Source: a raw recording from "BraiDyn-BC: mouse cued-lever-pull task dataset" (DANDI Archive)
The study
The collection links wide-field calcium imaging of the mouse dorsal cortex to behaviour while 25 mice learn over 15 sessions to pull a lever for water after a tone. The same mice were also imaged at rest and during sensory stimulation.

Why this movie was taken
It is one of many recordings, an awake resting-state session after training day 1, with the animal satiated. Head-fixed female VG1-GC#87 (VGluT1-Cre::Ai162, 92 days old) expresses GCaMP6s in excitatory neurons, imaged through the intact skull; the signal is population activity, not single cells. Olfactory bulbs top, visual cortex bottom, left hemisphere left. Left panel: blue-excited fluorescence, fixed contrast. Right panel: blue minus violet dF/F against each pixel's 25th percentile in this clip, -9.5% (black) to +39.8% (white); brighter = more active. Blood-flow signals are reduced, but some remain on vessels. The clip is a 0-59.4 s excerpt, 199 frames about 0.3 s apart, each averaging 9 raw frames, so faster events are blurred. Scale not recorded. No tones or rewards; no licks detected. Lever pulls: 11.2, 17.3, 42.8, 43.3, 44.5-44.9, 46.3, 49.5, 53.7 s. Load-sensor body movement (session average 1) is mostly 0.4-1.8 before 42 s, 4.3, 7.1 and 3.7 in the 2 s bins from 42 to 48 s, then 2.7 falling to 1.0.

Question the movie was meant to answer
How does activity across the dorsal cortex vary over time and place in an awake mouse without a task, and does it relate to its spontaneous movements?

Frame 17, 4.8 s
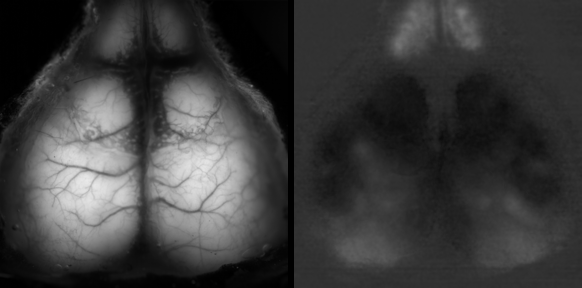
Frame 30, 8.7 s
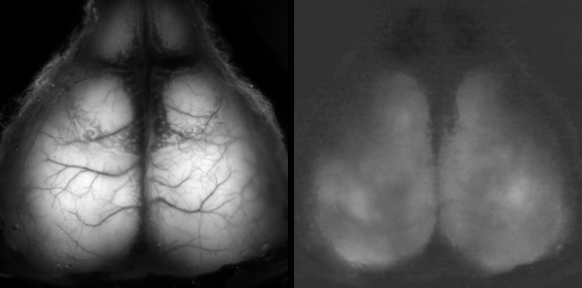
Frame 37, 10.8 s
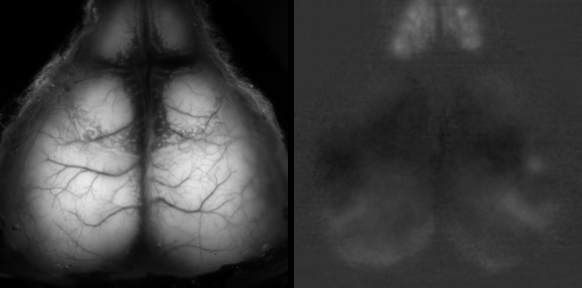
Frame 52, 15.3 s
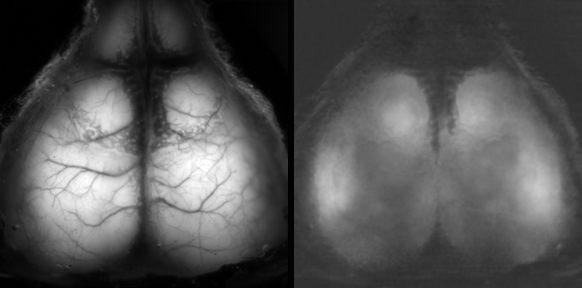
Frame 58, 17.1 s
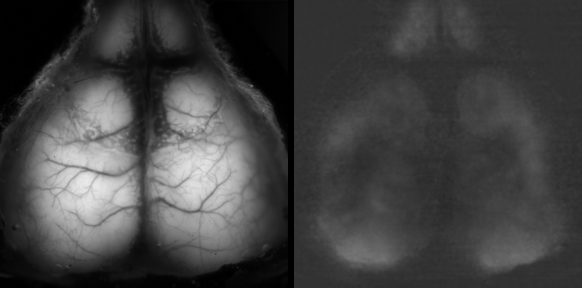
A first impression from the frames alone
A pinpoint lateral somatosensory focus stays active inside silent barrel cortex, and appears when the olfactory bulbs are active. Seen: a small bright spot sits at about the same right lateral place at 3.3, 10.8, 42.3 and 45.6 s, at the edge of or inside a dark lateral somatosensory area. The olfactory bulbs are bright in all four frames. At 43.2-44.1 s a compact left focus at roughly the mirror position is strong beside a dark patch, with the bulbs at their brightest. Notes treat the 10.8 s spot only as a one-off local input. Established: orofacial skin is mapped in lateral somatosensory cortex, and bulb output follows sniffing. Inference: this could be a nose or upper-lip representation driven by sniff-related nostril movement or airflow, separable from the whisker network. A residual vessel or skull feature is the main alternative.

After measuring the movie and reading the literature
Small lateral cortex spot appears during activity bouts
In one resting mouse a small spot in lateral touch cortex lights up alongside the olfactory bulbs in several brief bouts, but it fails at the strongest bout and, in four other clips with licking, the same region goes with licking rather than with the bulbs.

Untested first: nothing in these clips measures sniffing, nose, lips or whiskers, and no touch map was available, so what drives the spot, and which body part it stands for, is unknown.

What is seen is a real small spot in lateral touch cortex. On the right it recurs within a few pixels in bouts near 3-5, 10-12, 17 and 41-43 s; a strong mirror spot appears on the left at 43-44 s. It is in the blue calcium channel, with the reconstructed violet signal slightly opposite, so subtraction or vessels are unlikely to have made it.

In this clip the right spot does go with the olfactory bulbs. It is present in 78% of bulb-bright frames against 21% of others. With surround and body movement removed, r is 0.39 before 42 s, stays at 0.27-0.43 when any of the three bouts is dropped, and is 0.49 for the clip without 42.9-45 s. Measured lever and body movement predict it less well (0.10 and 0.13). These results favour the first reader. Against, with the strongest bout included r is 0.00: the right spot is lost as the bulbs peak, although bright, partly clipped neighbouring cortex confuses that moment. The left site links to the bulbs only in that one bout (0.11 without it).

The other movies do not repeat the bulb link. The spot is seen in 3 of 5: the same mouse on day 6 and two other mice. In the four with licks, the site goes with licking at 8 of 8 locations (0.18-0.61), in the top 1-8% of cortical positions, while bulb partials run from -0.39 to 0.03. Before licking was removed, one site of six had a positive bulb partial (0.17). In rec_16131132 bright bulbs come with a dark lateral area and no compact spot.

The best reading, about 60%, is an ordinary body-map patch at the edge of the whisker field, driven by face or contact input during bouts in which bulbs also rise. The lick link fits the reader's orofacial idea but not its sniffing cause, which stays at about 20%. Licking cannot be the trigger in the resting clip, where none was detected. Contrast with a dimmed surround may contribute.

The nearest paper opened, PMC6972923, maps lateral whisker, lip and paw responses by passive touch. What remains new is only the spontaneous, bout-linked appearance; passages read in the source do not report it.

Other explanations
1. Sniff-driven nose or upper-lip patch (the reader's). For: right-bulb partial 0.39 before 42 s, robust to dropping any bout, 0.49 without the peak bout; sniff-nose-whisk coupling is established. Against: lost at bulb peak, left absent in two bulb bouts, bulb partial not positive in 0 of 4 lick movies (highest 0.03), bright bulbs without spot in rec_16131132. Before licking was removed, one of six task sites did have a positive bulb partial (day 13 left, 0.17, p=0.039). One-sided nose movement is documented, so one-sidedness does not exclude it. About 20%.
2. Few-whisker touch of lever, pawrest or spout. For: compact, switches side. Against: no whisker measurement. A version of the best explanation.
3. Exposure by contrast: the surrounding whisker field dims in bouts and reveals an ordinary patch. For: cortex-wide blob counts are higher in bulb-high frames in 6 of 6 movies (5.0 vs 4.3 main). Against: the right site's own signal rises in frames 34-36 and exceeds 99.8% of positions. About 15%.
4. Vessel, skull or subtraction error. Against: present in blue, opposite in implied violet. About 5%.

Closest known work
Nearest: PMC6972923 (opened, passages). Same: localized responses in lateral S1 and S2 and a body map with lip and paw in mouse. Differs: voltage dye, passive touch. Left as new: only the spontaneous, bout-linked appearance in resting wide-field data.
PMC8285666 (opened, passages): wide-field imaging in a lick task; focal wS1 and wS2 whisker responses, suppression of tongue-jaw areas. Differs: evoked, no bulb.
PMC4887653 (opened, passages): sniffing, whisking and nose motion phase-locked in brainstem. Differs: no cortical imaging.
PMC9250522 (opened, passages): odours modulate barrel cortex neurons. Differs: two-photon, odour stimulus.
PMC3403600 (abstract opening only): barrel gamma and respiration-band coupling. PMC6859494 (abstract opening only): tongue-jaw motor cortex in licking.

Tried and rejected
Raw focus-bulb correlation before 42 s (R -0.16, L -0.40): dominated by lateral network activity. DoG alone: inflated by the broad lateral band, so a two-dimensional blob test was added. Lag: correlation peaks 0.6-0.9 s before the bulb (0.38 vs 0.33 at zero lag), but at 10 s both rise together; no lead claimed. Automated blob search in other mice missed the rec_16130796 frame-2 spot later seen by eye, so its absences are weak.
Could processing make it? Not the spot: it is in the blue panel. Processing can affect its size and timing: 9-frame averaging hides sniff-rate events, the 25th-percentile baseline defines 'dark', clipping (up to 2,176 pixels, frames 145-150) hides the bulb peak and distorts the right ring, and the 59 s excerpt gives only three bouts before 42 s.

